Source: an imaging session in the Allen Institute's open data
# Less than a millimetre changes which motor cortex cells fire during a drink

A mouse drank 53 times from a moving spout. Each time the valve opened for the same length of time, and the tongue made about the same number of licks. Yet one neuron in its motor cortex fired strongly through 32 of those drinks and stayed quiet through the other 21. The two sets of drinks differed in where the spout had stopped, by 0.7 to 0.8 mm. That small gap predicted the cell's response every time, and nine other cells leaned the opposite way.

The experiment was meant to teach the mouse to control a different neuron, and the mouse did not get better at that. What the session shows instead is how a small sample of motor cortex cells divides up waiting for water, reaching for it and drinking it.

## The circuit and the task

Layer 2/3 of primary motor cortex is known to combine input from sensory cortex, thalamus and frontal cortex. Its excitatory cells are connected to each other and drive the deeper cells that send commands to the brainstem and spinal cord. Here, 24 hand-picked cells were followed near the top of that layer, 125 µm deep, in a head-fixed male mouse nearly seven months old. Its excitatory neurons made GCaMP6s, a protein that brightens when a cell fires and fades over about a second. Activity is given as the percentage rise above a cell's own quiet baseline. A "burst" is an event that at least doubles the brightness.

One cell, the conditioned neuron, controlled the spout. After a start tone, its activity moved the spout toward the mouth in steps of 0.685 mm. If the spout covered 6 mm within ten seconds, the next lick released water. Otherwise the trial was a miss. Either way, the spout stayed where it had stopped until just before the next tone. The cells were watched through four minutes of rest and then 100 trials lasting 23 minutes.

A blue light came on for a few seconds after every trial, rewarded or not. The records call it photostimulation but give no target, so it may have acted on the brain. Licks were registered only when they touched the spout, and no video was available. Anything said below about posture or paws is therefore inference.

## One cell fires only for the nearer drink

Nine steps were enough to earn water, but the spout could keep stepping until the rewarded lick. On 21 trials it stopped after the ninth step, the far position. On 32 trials it took at least one more step and ended at or just short of its forward limit, the near position. The two kinds of trial were mixed throughout the session, though not assigned at random.

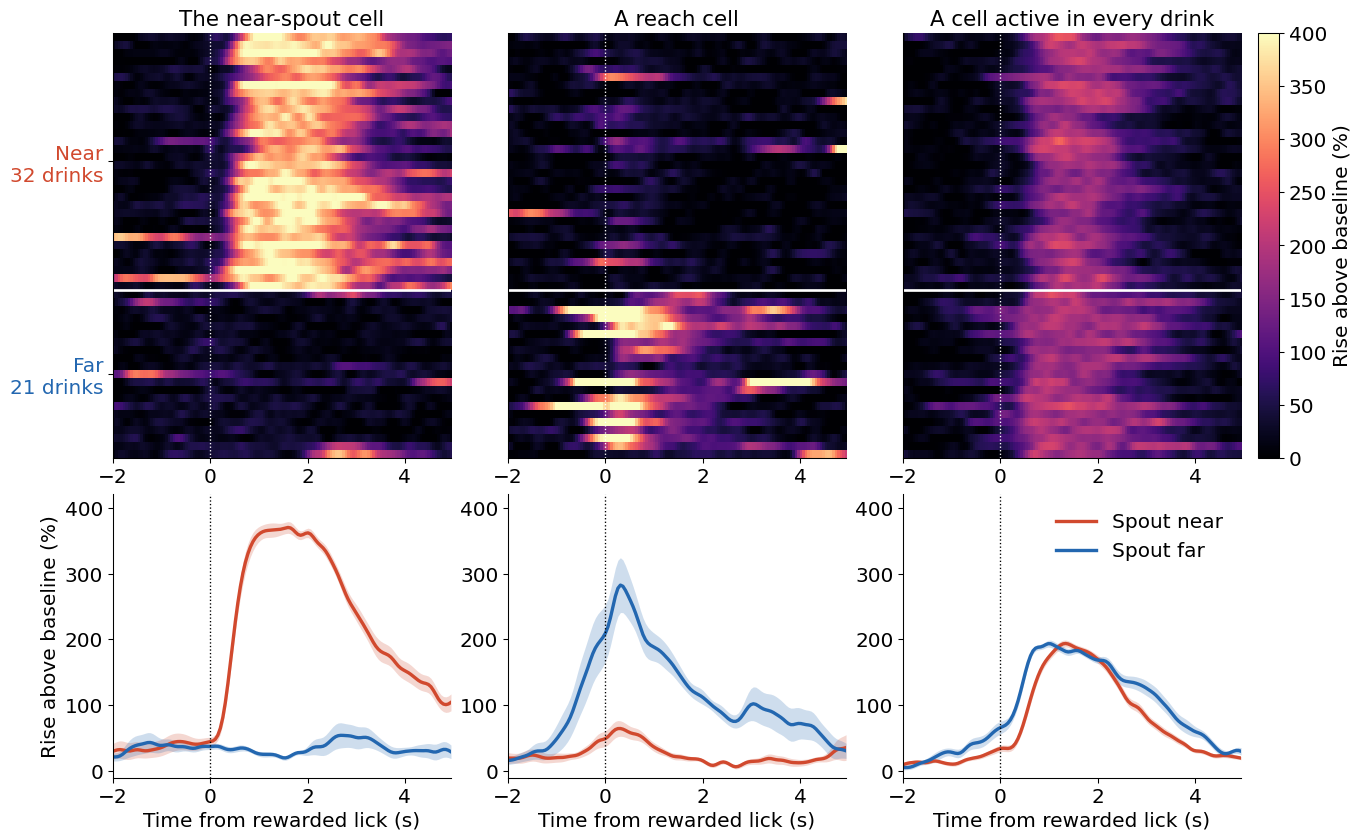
Each row in the upper panels is one drink, and the lower panels show the averages. Between 0.5 and 2 seconds after the rewarded lick, the cell on the left stood 348% above baseline on near drinks and 27% on far drinks. The two ranges did not come close to touching: the weakest near response was 235% and the strongest far response was 57%. The cell reached half its peak about 0.4 seconds after the rewarded lick.

The amount of licking does not explain this. The mouse made 14.7 licks in the first two seconds when the spout was near and 14.2 when it was far, with the rhythm only 4% slower when far. Another cell, shown on the right, fired on all 53 drinks and hardly distinguished them, at 168% and 182%.

A stronger rival is the conditioned neuron, because its bigger bursts tended to carry the spout farther. But among 19 trials with bursts of matched size, the near-spout cell still gave 354% on near drinks and 29% on far ones. On one trial the spout crept into the near position with no burst at all, and the cell responded in full. Movement of the brain is also an unlikely cause. The tissue shifted only one or two micrometres during drinking, and near and far drinks with similar shifts still differed more than tenfold.

The cell is not a pure gauge of distance, however. After five of the far drinks it fired late, as licking ended or afterwards. It also fired strongly during one unrewarded bout of licking at the far position, so water is not required. And it often fired again while the spout stayed near, averaging about 120% well after the last registered lick. The likeliest reading is that it belongs to a particular contact with the spout, or a particular way of drinking, which the near position always brought about. A touch on the lip or a placement of the paws would fit. So would a touch on the whiskers, since in a study of this task the spout carried a pole that they could feel (Daie and colleagues, 2026 preprint). Cells in the tongue and jaw region of mouse motor cortex are known to encode the direction of a lick (Mayrhofer and colleagues, 2019), though this recording cannot say which body part is involved here.

## Six cells work hardest when the spout is barely in reach

Nine of the other cells were reliably more active during far drinks. The clearest, in the middle of the figure above, gave 173% when the spout was far and 33% when it was near. Even without the near-spout cell and the conditioned neuron, the remaining 22 cells identified the spout's position with 91% accuracy on held-out drinks.

Six of the nine also rose together just before the reward. I call them reach cells, as a description of when they fire. They had a head start on far trials, when the spout approached more slowly and the mouse more often licked early. Just before the ninth step they already stood at 161%, against 83% on near trials. But the difference during the drink survived allowing for this, and the two most selective kept a threefold preference on trials with no early licks.

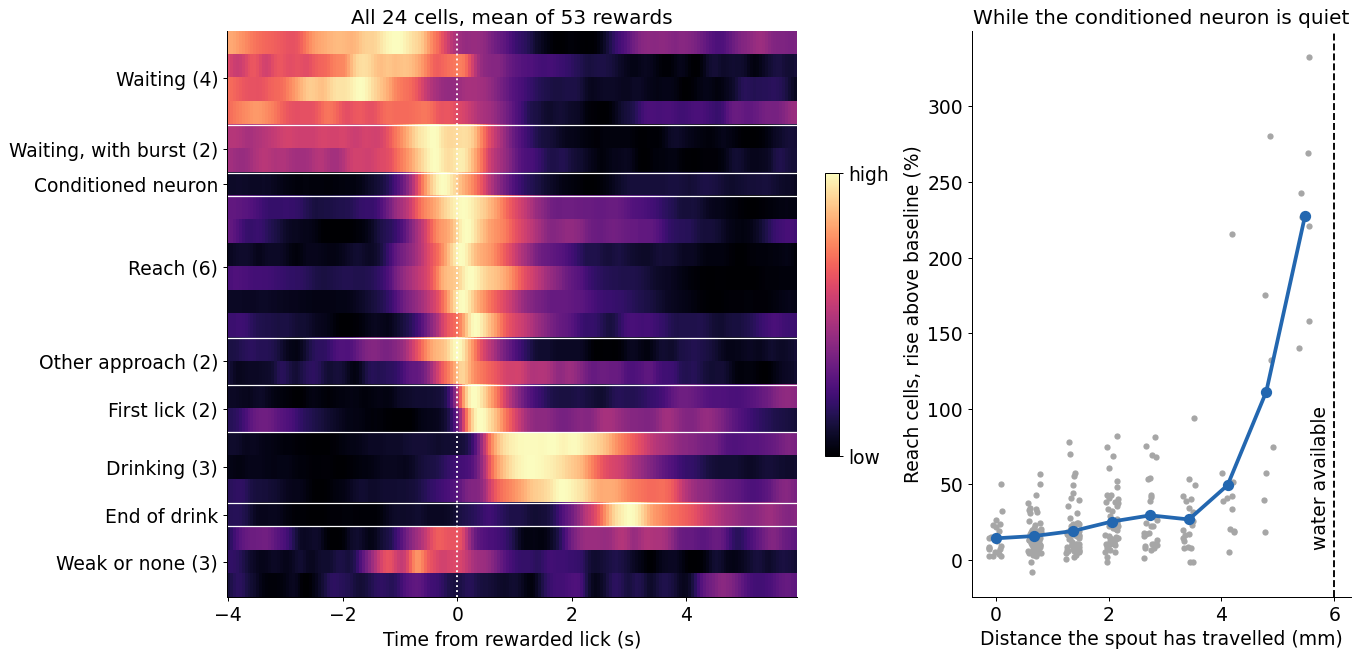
The right panel shows the reach cells at moments when the conditioned neuron was not bursting and small fluctuations were nudging the spout forward. Each grey dot is one trial. Over the first 3.4 mm of travel the cells stayed at 14–30% above baseline. They then climbed to 49% at 4.1 mm, 111% at 4.8 mm and 227% at 5.5 mm, one step short of water.

Only seven trials contribute to each of the last two points. Still, in all seven trials that allowed a direct comparison, the cells were more active with the spout almost in reach than with it distant. Elapsed time was not the cause, since late in trials with a distant spout they stayed at 22%. At 4.8 mm the tongue had not yet touched. At 5.5 mm it was hitting the spout on every trial, so the top of the climb is activity during licking that earned nothing.

These cells also varied together. From one reward to the next, with spout position accounted for, pairs of reach cells had a median correlation of 0.41, and two were alike enough to be parts of one neuron. Their median correlation with the conditioned neuron was −0.12. They probably share an input, and my guess is that it reflects the effort of stretching toward the spout. In keeping with that, the brain shifted more during far drinks, by about 2.0 µm against 1.2 µm, as it might if the animal strained harder. Whisker touch or expectation of water could add to the early rise, though expectation would not explain why the preference for the far spout lasts into the drink.

## Activity passes through the cells in a consistent order

The left panel of the same figure shows all 24 cells around the reward, each scaled to its own range. Twenty-one changed more than they did around randomly shifted times. Their average order was stable, with a rank correlation of 0.90 between odd and even rewards for the 17 cells that had a clear rise.

Two cells led, reaching half their peak about 1.0 second before the rewarded lick, although they burst there on only 32 and 16 of the 53 rewards. The conditioned neuron, which has to come early because it brings the spout, followed at 0.75 seconds before the lick. The reach cells overlapped it, between 0.8 and 0.3 seconds before. Two cells marked the rewarded lick itself, rising within about a tenth of a second; one of them did so on 47 of the 53 rewards. Three drinking cells, including the near-spout cell, came on about half a second into the drink. Last came a cell that rose 0.3 seconds after the final lick, bursting on 23 of the 53 rewards. The light came on at about that time too, but after misses the same light did not drive this cell.

Three cells were weakly tied to the reward or not at all, although each produced one to three bursts a minute. The start tone had remarkably little effect. On trials that followed a miss, when no drinking activity lingered, none of the 24 cells responded reliably to it.

The order need not mean that each cell excites the next. Each stage coincides with a different act, so the sequence more probably follows the animal's movements and the sensations they cause. Resting activity supports this. The reach cells averaged 0.3 bursts a minute at rest and 4.0 during the task. The three drinking cells produced a single burst between them in the whole rest period, against 2.8 a minute each during the task.

## The conditioned neuron has partners only while the mouse waits for water

Cells that fire with the conditioned neuron could simply be reacting to the spout that it moves. The pauses after misses test this, because the neuron went on bursting while the spout stood still.

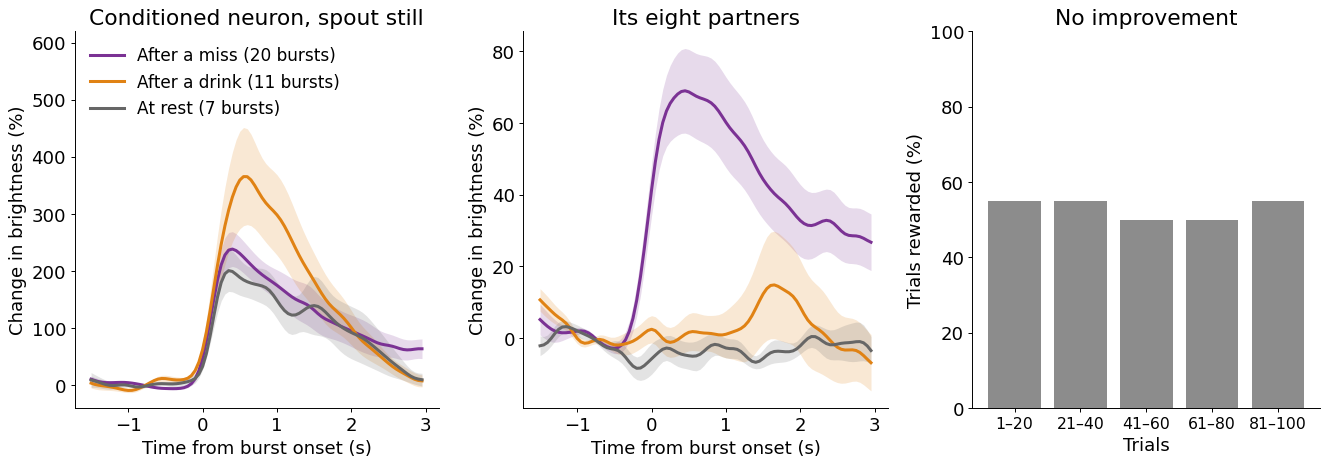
In 20 such bursts, with no licks registered nearby, eight other cells rose with it by an average of 65%, or 48% in the ten that came after the light had gone off. They included five of the reach cells and the two cells that lead the reward sequence. The same eight rose by 50% with bursts during trials. Three of them were ahead of the conditioned neuron, by 0.17 to 0.20 seconds, so its burst is unlikely to have started theirs.

At rest the conditioned neuron produced seven well-separated bursts of similar size, and the eight partners did nothing: their average change was −4%. Nor did they follow 11 bursts in the pauses after drinks, changing by 1%, although those bursts were larger on average. The samples are small, but the contrast is clear. It argues against the conditioned neuron being strong enough to recruit these cells by itself, and against its light simply spilling into their signals.

A common input that is engaged while the mouse waits for water is the probable explanation. The brain shifted by about 0.4 µm around the bursts that followed misses. That is tiny beside a cell body, but it hints that the animal moved. My guess is that many of the bursts that earned water were part of a fidget or postural adjustment. The link was loose in the other direction, since only 15 of 69 large events in the partner group, away from licking, came with a burst in the conditioned neuron.

## The conditioned neuron did not gain from practice

In the study by Daie and colleagues, mice typically improved within tens of trials, and the conditioned neuron's response grew about 2.2-fold by trial 40. That did not happen here. Successive blocks of 20 trials yielded 11, 11, 10, 10 and 11 rewards, as the right panel above shows. Successful trials took a median of 4.8 seconds and did not get reliably shorter.

The neuron did control the outcome. It burst just before the spout arrived on 45 of the 53 rewarded trials, and reached burst level during only 4 of the 47 misses. But its rate stayed between 3.6 and 4.8 bursts a minute in every block, and the bursts did not grow. The rate at rest was 2.1 a minute, based on too few events to be sure of a difference. The experimenter lowered the threshold for moving the spout three times. After the first few trials, this only offset a fading of the cell's baseline brightness by about 12%.

Nor were the bursts aimed at the period when they counted. They came at 3.8 a minute while the spout could move, and at 6.5 a minute in the three seconds after a miss, when they were useless. That excess could be chance, or the light may have provoked some of them.

One session cannot show why learning failed, and the mouse's earlier training is not known. One possibility is that success was already cheap, at about one trial in two. Another is that feedback was muddy, because the spout took a median of four steps even on misses, probably driven in large part by noise in the signal. A third is that the light interfered; no trial was run without it.

## Six waiting cells stay quiet for much longer than the drink

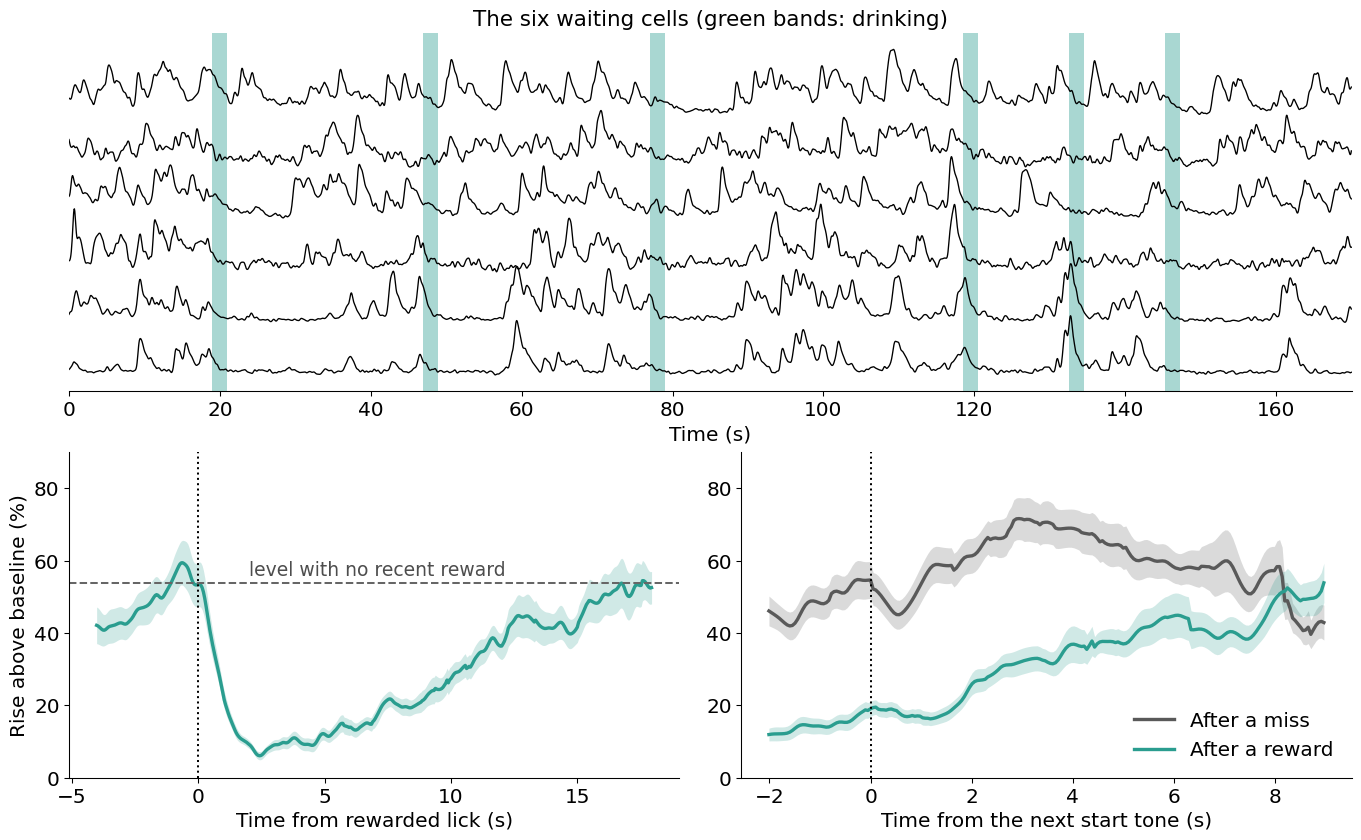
Six cells fired repeatedly while the mouse waited, both during trials and in the pauses after misses. Four of them were almost as active at rest. The other two, the pair that leads the reward sequence, were active mainly in the task. Those two were so alike, with a correlation of 0.76, that they could be parts of one neuron.

All six fell quiet around the drink, and the first four began to fade on average half a second or more before the rewarded lick. With no recent reward the six averaged 54% above baseline, and two seconds after a reward they were at 9%. The group fell below half its usual level after 51 of the 53 rewards. Licking lasted about two seconds, but the individual cells took 6 to 12 seconds to recover halfway, and the group needed about 15 seconds to recover fully. The slow fading of the indicator cannot produce this, because it prolongs brightness and does not delay a return to firing. Nor did the light start the fall, which began before it and did not occur on misses.

The spout stayed at the mouth until the next trial, typically seven seconds after a reward. Most of the recovery came after it withdrew, and the cells tended to return sooner when it withdrew sooner. In the new trial's first two seconds they stood at 18% after a reward and 53% after a miss. The 24 cells together revealed the previous outcome on held-out trials with 97% accuracy just before the tone, helped by lingering drinking activity, and 86% just after it. Accuracy was about 70% from two to eight seconds into the trial, and then fell to chance, which is 50%.

This trace of the past had no clear consequence. Activity before the tone predicted the coming outcome with only 52% accuracy. The mouse succeeded on 44% of trials after a reward and 62% after a miss, a difference that could be chance.

Deeper cells in mouse motor cortex have been reported to carry the outcome of one trial into the next (Levy and colleagues, 2020), and the waiting cells resemble that. But they need not be evaluating success. They also dropped in two of three long bouts of unrewarded licking, and in the third they were already low. Local inhibition recruited by reaching and drinking could start the silence. Its long duration more likely reflects the animal's situation: a spout still at its mouth, then a gradual return to attentive waiting.

## What this session adds

In this one mouse, the upper layer of motor cortex held cells active during waiting, the spout's final approach, the first lick, drinking and stopping. The fractions describe a small hand-picked sample and not the layer as a whole. The sharpest result is that two drinks which look nearly the same to a lick sensor can engage very different cells.

That matters for interpreting learning in this task. A neuron that learned to burst harder would bring the spout closer, and the closer spout could itself turn some cells on and others down. Such changes could look like rewiring of the circuit, or like a new signal for reward, when the animal was only drinking from a slightly different place.

